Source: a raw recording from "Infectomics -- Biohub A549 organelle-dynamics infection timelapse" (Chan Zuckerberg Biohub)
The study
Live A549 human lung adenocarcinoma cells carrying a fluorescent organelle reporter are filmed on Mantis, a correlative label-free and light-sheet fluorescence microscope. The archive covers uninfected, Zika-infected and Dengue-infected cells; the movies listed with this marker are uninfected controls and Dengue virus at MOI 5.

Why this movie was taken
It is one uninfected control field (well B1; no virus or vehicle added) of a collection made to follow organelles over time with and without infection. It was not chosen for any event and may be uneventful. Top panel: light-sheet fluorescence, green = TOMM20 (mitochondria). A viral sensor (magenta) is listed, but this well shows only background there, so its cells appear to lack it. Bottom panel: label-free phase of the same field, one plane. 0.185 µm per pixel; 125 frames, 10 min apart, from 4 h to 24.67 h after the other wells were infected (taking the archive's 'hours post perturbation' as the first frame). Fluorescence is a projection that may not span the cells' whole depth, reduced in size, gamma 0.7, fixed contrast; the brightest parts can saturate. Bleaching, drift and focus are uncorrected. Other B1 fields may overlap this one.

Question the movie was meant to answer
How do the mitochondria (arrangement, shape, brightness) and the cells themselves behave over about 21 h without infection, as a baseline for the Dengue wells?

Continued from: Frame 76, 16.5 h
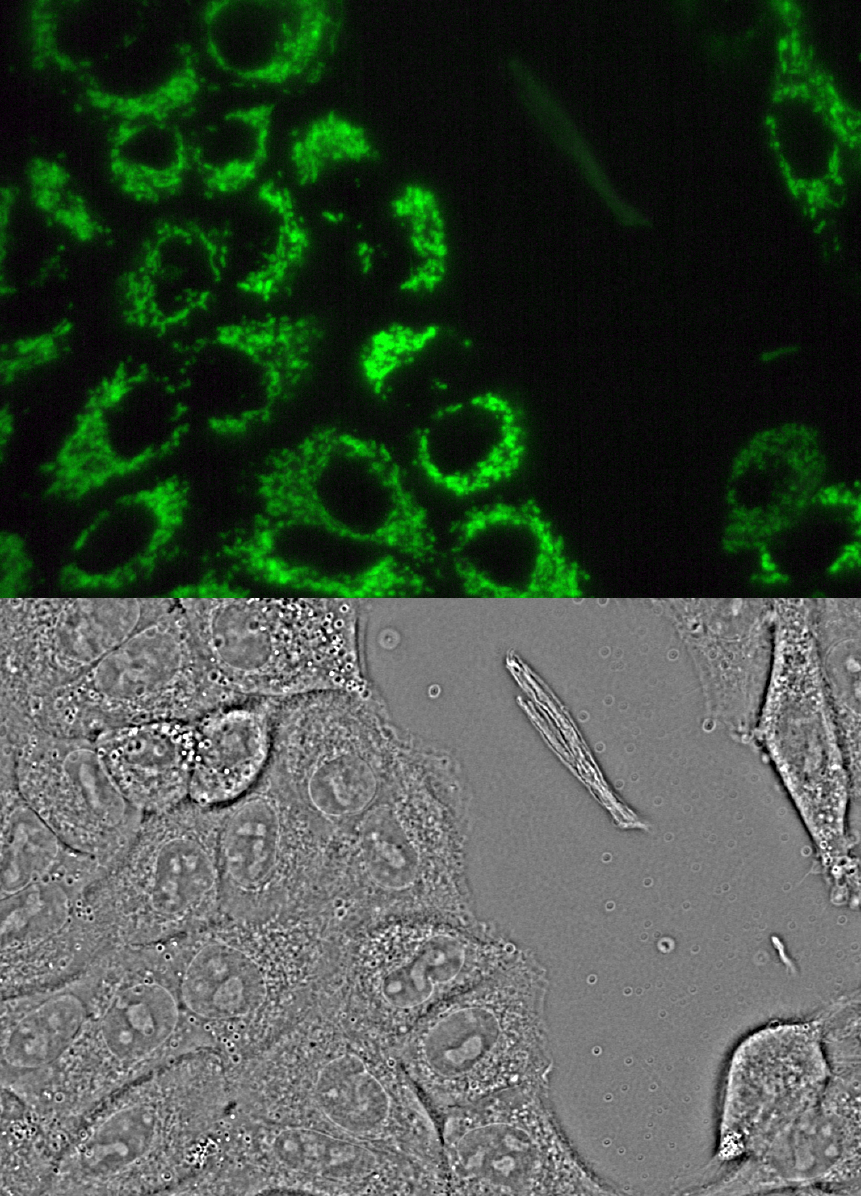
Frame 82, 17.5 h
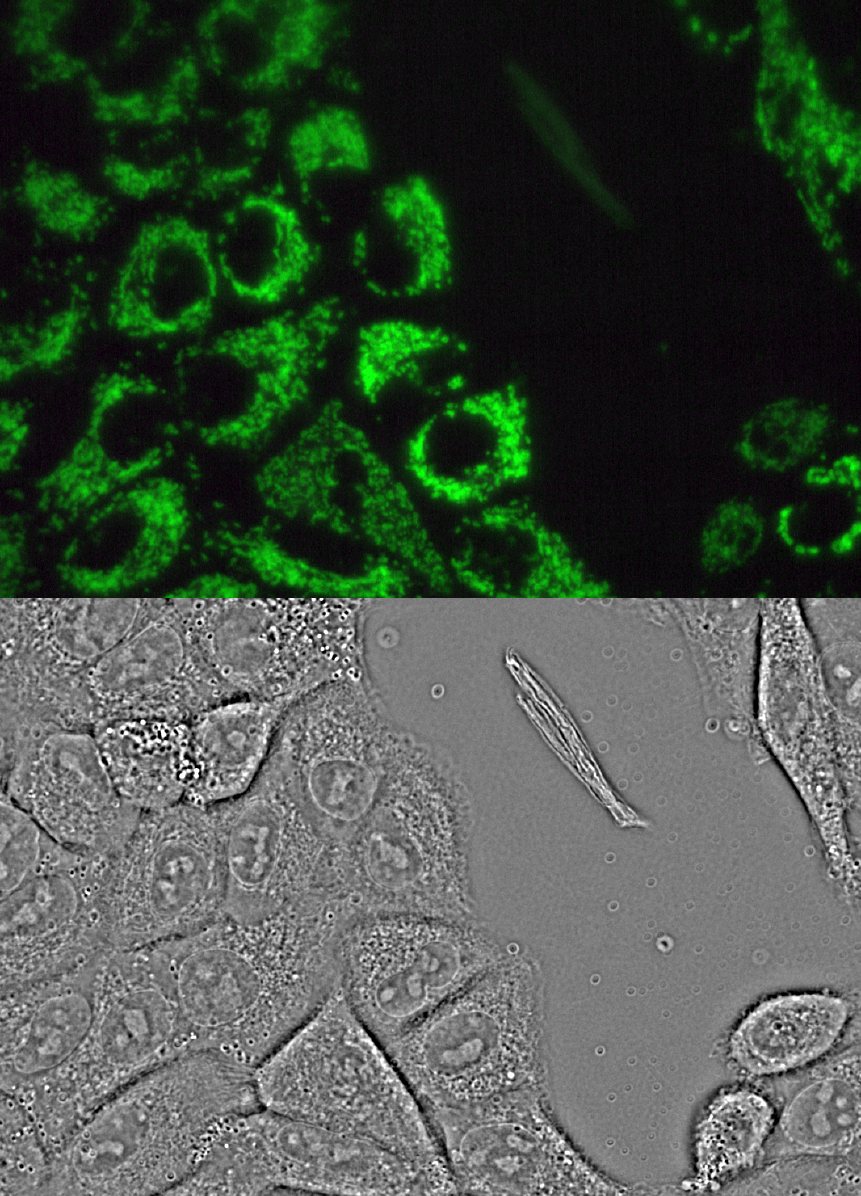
The lower cell across the gap was entering mitosis at 16.5 h: it is a sphere by 16.7 h and cleaves by 16.8 h, making this the ninth division. Tether recoil alone is therefore ruled out as the cause of its rounding. Both daughters inherit dim, dispersed mitochondria, but they look unequal: the upper one elongates by 17.2 h, while the smaller-looking lower one stays compact, so size asymmetry, slower respreading or a different height could all contribute.

An interior cell low in the sheet is probably entering mitosis too. Its mitochondria still border a clear nuclear void at 17.2 h, encroach on it at 17.3 h just as the margins draw in, and by 17.5 h they are short pieces filling much of a thick triangle. Network dispersal thus accompanies contraction and is well under way before full rounding.

The seventh pair's outward-facing crescents close into rings, so sister-avoiding polarity is temporary. The left granular daughter again looks thick, its nucleus hidden, so the flattening I reported was not stable or was partly focal.

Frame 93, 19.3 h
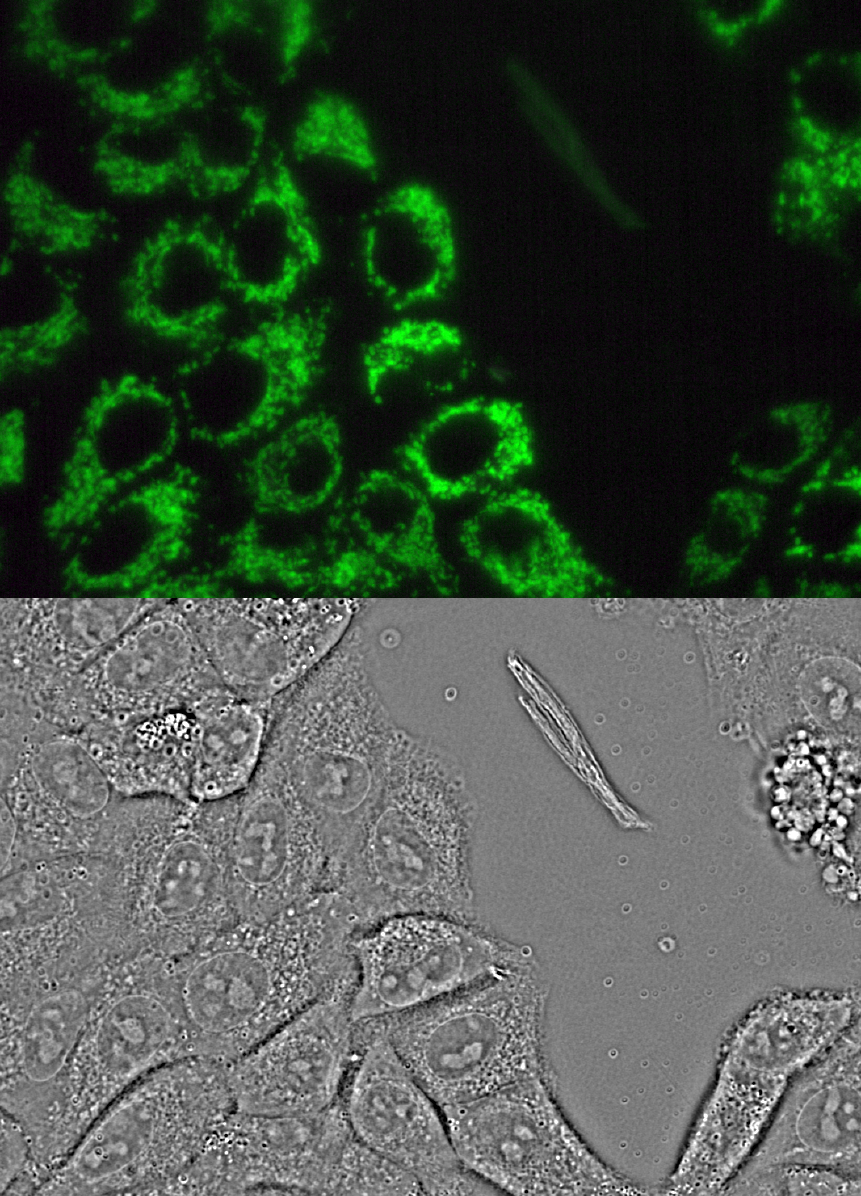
The spindle cell across the gap collapses, probably by apoptosis: it is still elongated at 18.7 h, but by 18.8 h has contracted into a blebbing mass trailing its thin tail, which is a separate rounded piece by 19.0 h. TOMM20 then gathers in a coarse clump that moves with the cell body, beside its neighbour's mitochondrial ring. Caspase-cleaved ROCK1 drives forceful contraction and blebbing in apoptosis elsewhere (PMC8087448), but no death marker is present and blebbing mitosis or another death route remains possible. If this is death, it belongs to the uninfected baseline and needs no virus.

The low interior cell makes the tenth division, a sphere by 17.7 h with mitochondria scattered throughout and cleaved by 18.0 h. Its daughters form mitochondrial rings and show flattened nuclei by 19.0 h. Their TOMM20 stays dimmer than neighbours' after flattening, so height alone is an unlikely explanation; lower reporter abundance is possible.

The ninth pair also respreads, its lower daughter elongating and both gathering mitochondria around voids, which favours delay over lasting failure to spread. The left granular daughter flattens again, granules massed toward its thick sister.

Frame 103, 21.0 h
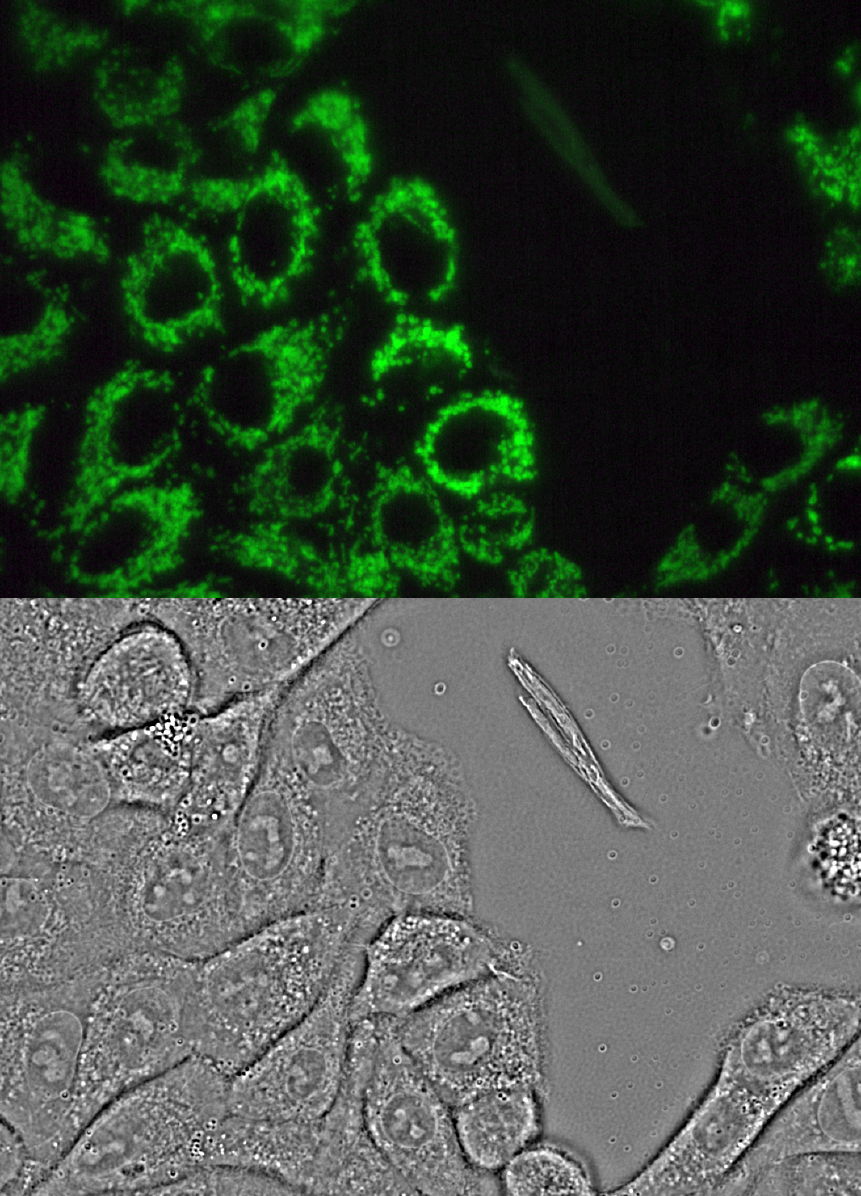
Two more cells enter mitosis, and one completes it. The gap-edge cell beneath the first pair, part of this sheet since the start, is still flat with a mitochondrial ring at 20.2 h. By 20.5 h it has drawn in and its mitochondria are dispersed short pieces filling the former nuclear void, consistent with fission and nuclear envelope breakdown. It is a sphere at 20.7 h and two round daughters by 20.8 h, both with mitochondria: the eleventh division. The cell above the granular pair is round by 20.7 h with dim, scattered mitochondria and has not cleaved; this is probably mitosis too. The slower granular daughter has meanwhile flattened by about 20.0 h, over eight hours after cleavage, so its spreading was delayed rather than lost.

Across the gap, the collapsed spindle cell compacts into a granular ball by 19.7 h and neither divides nor respreads, which strengthens death over blebbing mitosis. The ball carries its own coarse TOMM20 clump, which dims as it compacts and stays distinct from the brighter network beside the flat neighbour's nucleus.

One tenth-pair daughter now has a brighter, denser ring, while the other stays dim, so lower reporter abundance alone no longer explains both.

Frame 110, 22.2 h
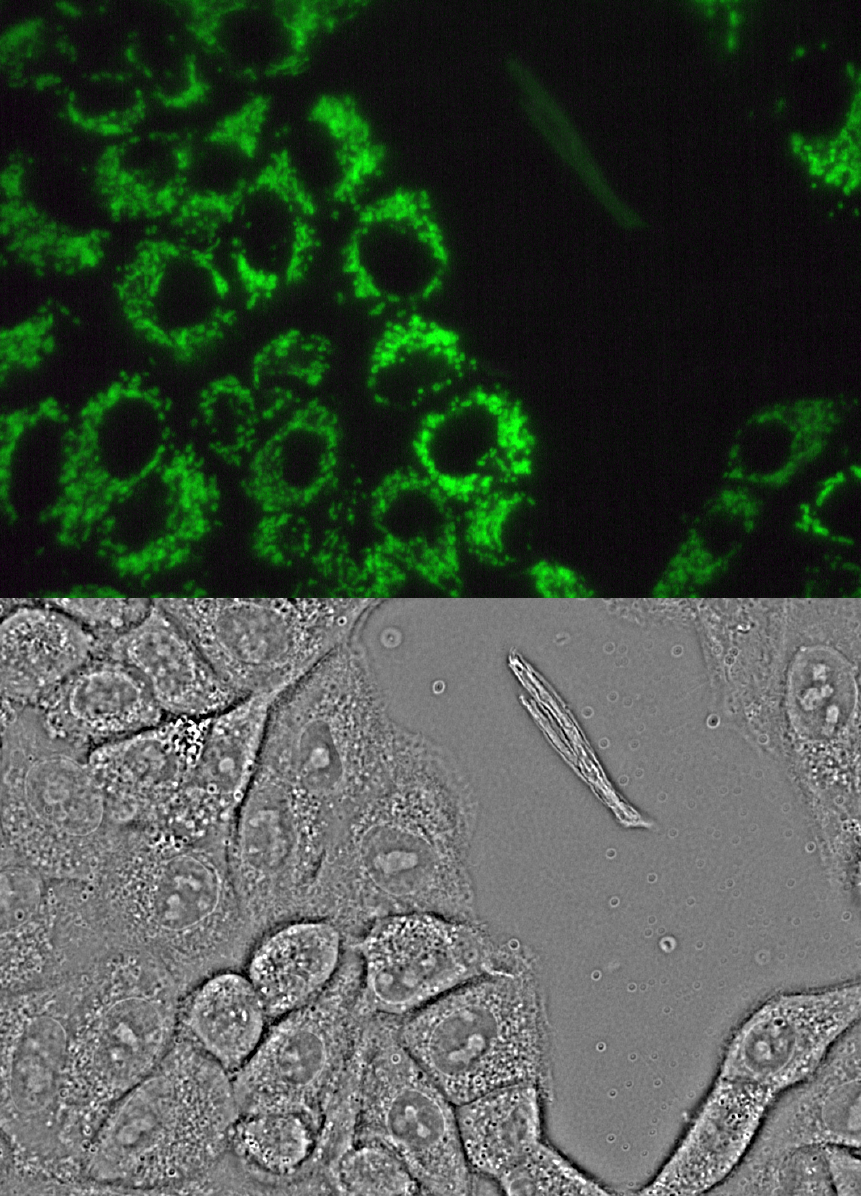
Three more divisions finish, so with the eleventh, four cells cleave within about 70 minutes; fifteen divisions spread at random over the recording would often produce such a run, so it need not mean synchrony. The cell above the granular pair cleaves by 21.2 h, confirming mitosis, and its daughters show nuclei by 22.2 h. A central interior cell and a lower one, the latter already contracting at 21.3 h, are spheres by 21.7 h and both cleave between 21.8 and 22.0 h. The central cell holds the gap-side nucleus of the long-abutting pair; it rounds alone with a single chromosome plate at 21.7 h while its partner stays flat, so they were two cells, not one binucleate cell. Its crescent becomes short pieces flanking a clear zone, probably the spindle region, then small rings in each daughter. A corner cell also rounds at 21.2 h and has probably divided.

The eleventh pair flattens, and its upper daughter gathers scattered mitochondria into a brighter, one-sided mass, consistent with fusion and perinuclear transport, though flattening into the imaged depth may add brightness.

Across the gap, the dead cell's granular remnant, its TOMM20 now faint, shifts outward at 21.8 h and has slipped out of the field by 22.0 h, consistent with a loosely attached dead cell. The bright network beside the flat neighbour's nucleus stays, as that neighbour's own.

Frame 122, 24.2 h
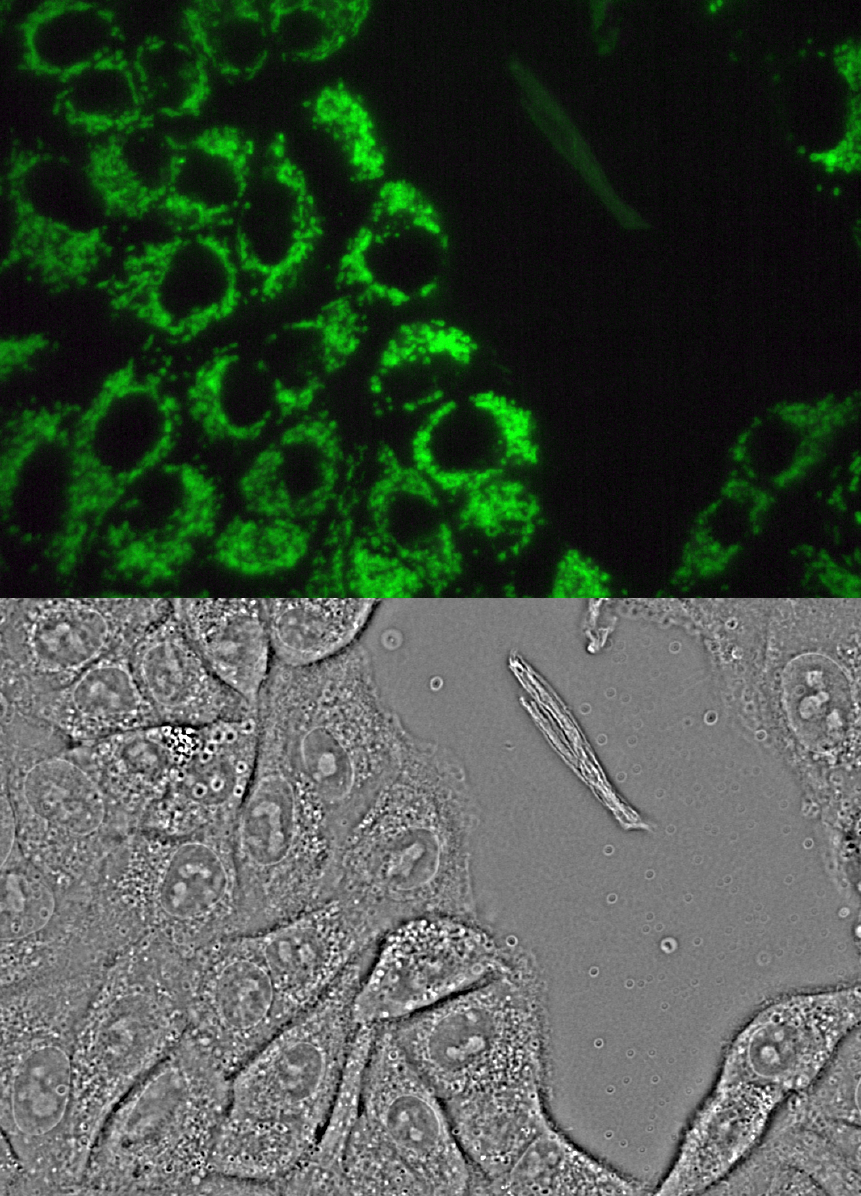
The sheet keeps proliferating while its latest daughters return to interphase. A cell at the upper sheet edge beside the gap balloons by 22.8 h, is a large sphere at 23.2 h and has split into two round daughters by 23.5 h. The nearer, better-seen daughter is flattening by 24.2 h.

The central interior pair shows mitochondrial recovery in order. Both daughters lose their roundness by about 22.8 h, with mitochondria still scattered across the cell body; voids open around the nuclei by 23.5 h, and by 24.2 h the network forms crescents facing away from the sister. Spreading thus precedes polarity. In other human cells mitochondria ride growing microtubule tips outward, away from the division plane, as division ends (PMC4538849), and a related route may act here, although this polarity appears two hours later. The lower division's daughter also flattens, but its mitochondria stay a compact mass without a clear void, so recovery times vary.

The slower granular daughter, flat since about 20 h, keeps a mitochondrial ring around its nucleus, so its network has rejoined the interphase pattern. The first pair's upper daughter at the gap edge remains thick, its nucleus obscured and crescent retained; mitotic entry cannot be called.

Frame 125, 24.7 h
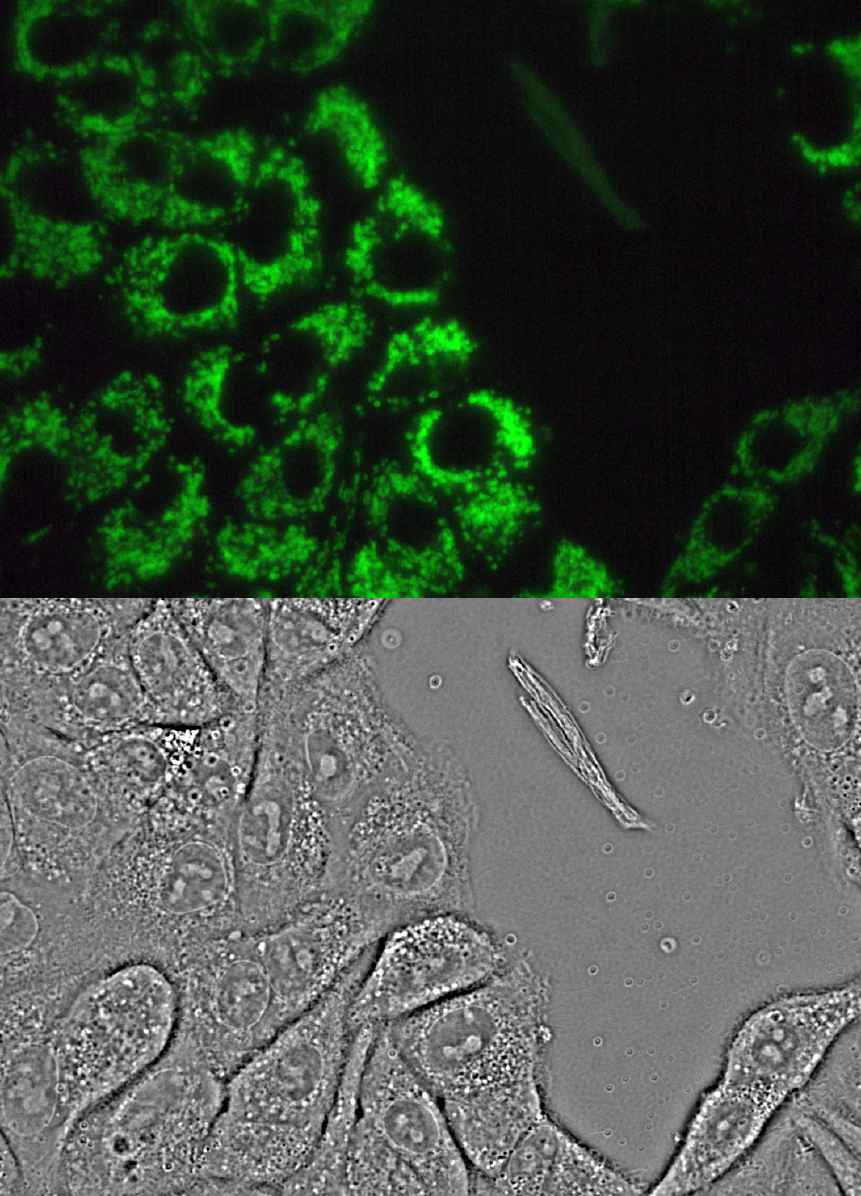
Another interior cell, at the lower left, is probably entering mitosis as the recording ends; it is the former abutting partner of the central cell that divided at 22.0 h. It is flat with a clear mitochondrial ring at 24.2–24.3 h. By 24.5 h its margins draw in and mitochondria encroach on the nuclear void, and by 24.7 h it is a thick teardrop, its nucleus obscured and short pieces spread through much of its body. Dispersal alongside contraction fits Drp1-driven fission and cortical tightening, as in earlier divisions, but without chromosomes or a furrow, contraction alone remains possible.

Interphase cells nearer the gap hold their layouts over the same half hour: the first pair's lower daughter keeps its ring and the central pair its outward-facing crescents. The dispersal is therefore particular to the contracting cell rather than a field-wide focus change. The thick gap-edge cell keeps its crescent and does not round, so it gives no further sign of mitosis.

For the Dengue comparison, this uninfected baseline therefore includes fragmentation, ring–crescent switching, uneven recovery after division and one probable death, so none of these alone would indicate infection.

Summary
These A549 cells keep proliferating as an adherent sheet, and the cell cycle, spreading and crowding repeatedly reorganise their mitochondria. In interphase, mitochondria form perinuclear rings or crescents that interconvert as nuclei shift, probably through microtubule transport. At mitotic entry, cells round and their filaments become short, dispersed pieces, consistent with Drp1-driven fission. Both daughters inherit mitochondria, usually respread within about half an hour, and rebuild perinuclear networks over minutes to hours.

At least fifteen divisions finished, from 4.2 to 23.5 h, and another cell was probably entering mitosis at 24.7 h. Four fell between 20.8 and 22.0 h, a run that random timing would often produce. The large gap-edge cell shows the full cycle: crescent, dispersal by 14.5 h, cleavage by 14.7 h, and a restored crescent in its gap-facing daughter by 15.5 h. Across the gap, one spindle cell collapsed at 18.8 h, probably dying, and its remnant slipped out of the field by 22.0 h. The sheet became more crowded, yet its middle free edge stayed within about 5 µm of its start, while its upper and lower flanks advanced roughly 10–15 µm.

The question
Partly answered. Uninfected cells stay viable and proliferative, with one probable death. Their mitochondria are mainly perinuclear, switch between ring and crescent (4.0, 8.2, 12.8 h), and fragment at mitosis (4.0 h; 14.5 h; the triangular cell at 17.5 h). Recovery is visible in the first daughters at 8.2 h and the gap-edge pair at 17.5 h. The baseline itself drifts: mean mitochondrial object length falls by about 15% between the first and last four hours, and by about a quarter in three other uninfected fields, one from another well, without loss of sharpness. TOMM20 brightness within cells falls by about a fifth over the same span, in all four fields; bleaching, projection depth and crowding could each explain it, so it is no evidence of changed protein. This movie alone gives no infection comparison or reliable rates.

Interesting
1. Mitochondria become more punctate across the field, and in three other uninfected fields too, so Dengue wells need time-matched controls. Crowding, nutrient depletion, light stress or a rising share of recent daughters could promote it. Confidence: moderate to high for the drift, low for the cause. Measure network length in full z-stacks, comparing sparse, refed and rarely illuminated cells, with or without Drp1 inhibition.

2. The granular cell gave most of its granules to one daughter (11.5–12.8 h), and the pair spread hours late, the granule-poor one only by about 20 h. Asymmetric vesicle inheritance might burden a daughter, but both spread slowly, the granule-poor one later, and the mother was already poorly adherent, so cause is doubtful. Confidence: high for the uneven inheritance, low for its effect. Label lipid droplets, lysosomes and focal adhesions, then track daughter pairs.

3. Several daughter pairs place mitochondria away from each other for hours before some crescents close into rings. In other human cells, Miro and Cenp-F carry mitochondria outward from the division plane on growing microtubule tips (PMC4538849), which could start this polarity; inherited centrosome position, contact cues and free edges could prolong it. Confidence: moderate. Image centrosomes and microtubules in pairs isolated on micropatterns, and perturb Cenp-F, cadherins or kinesin.

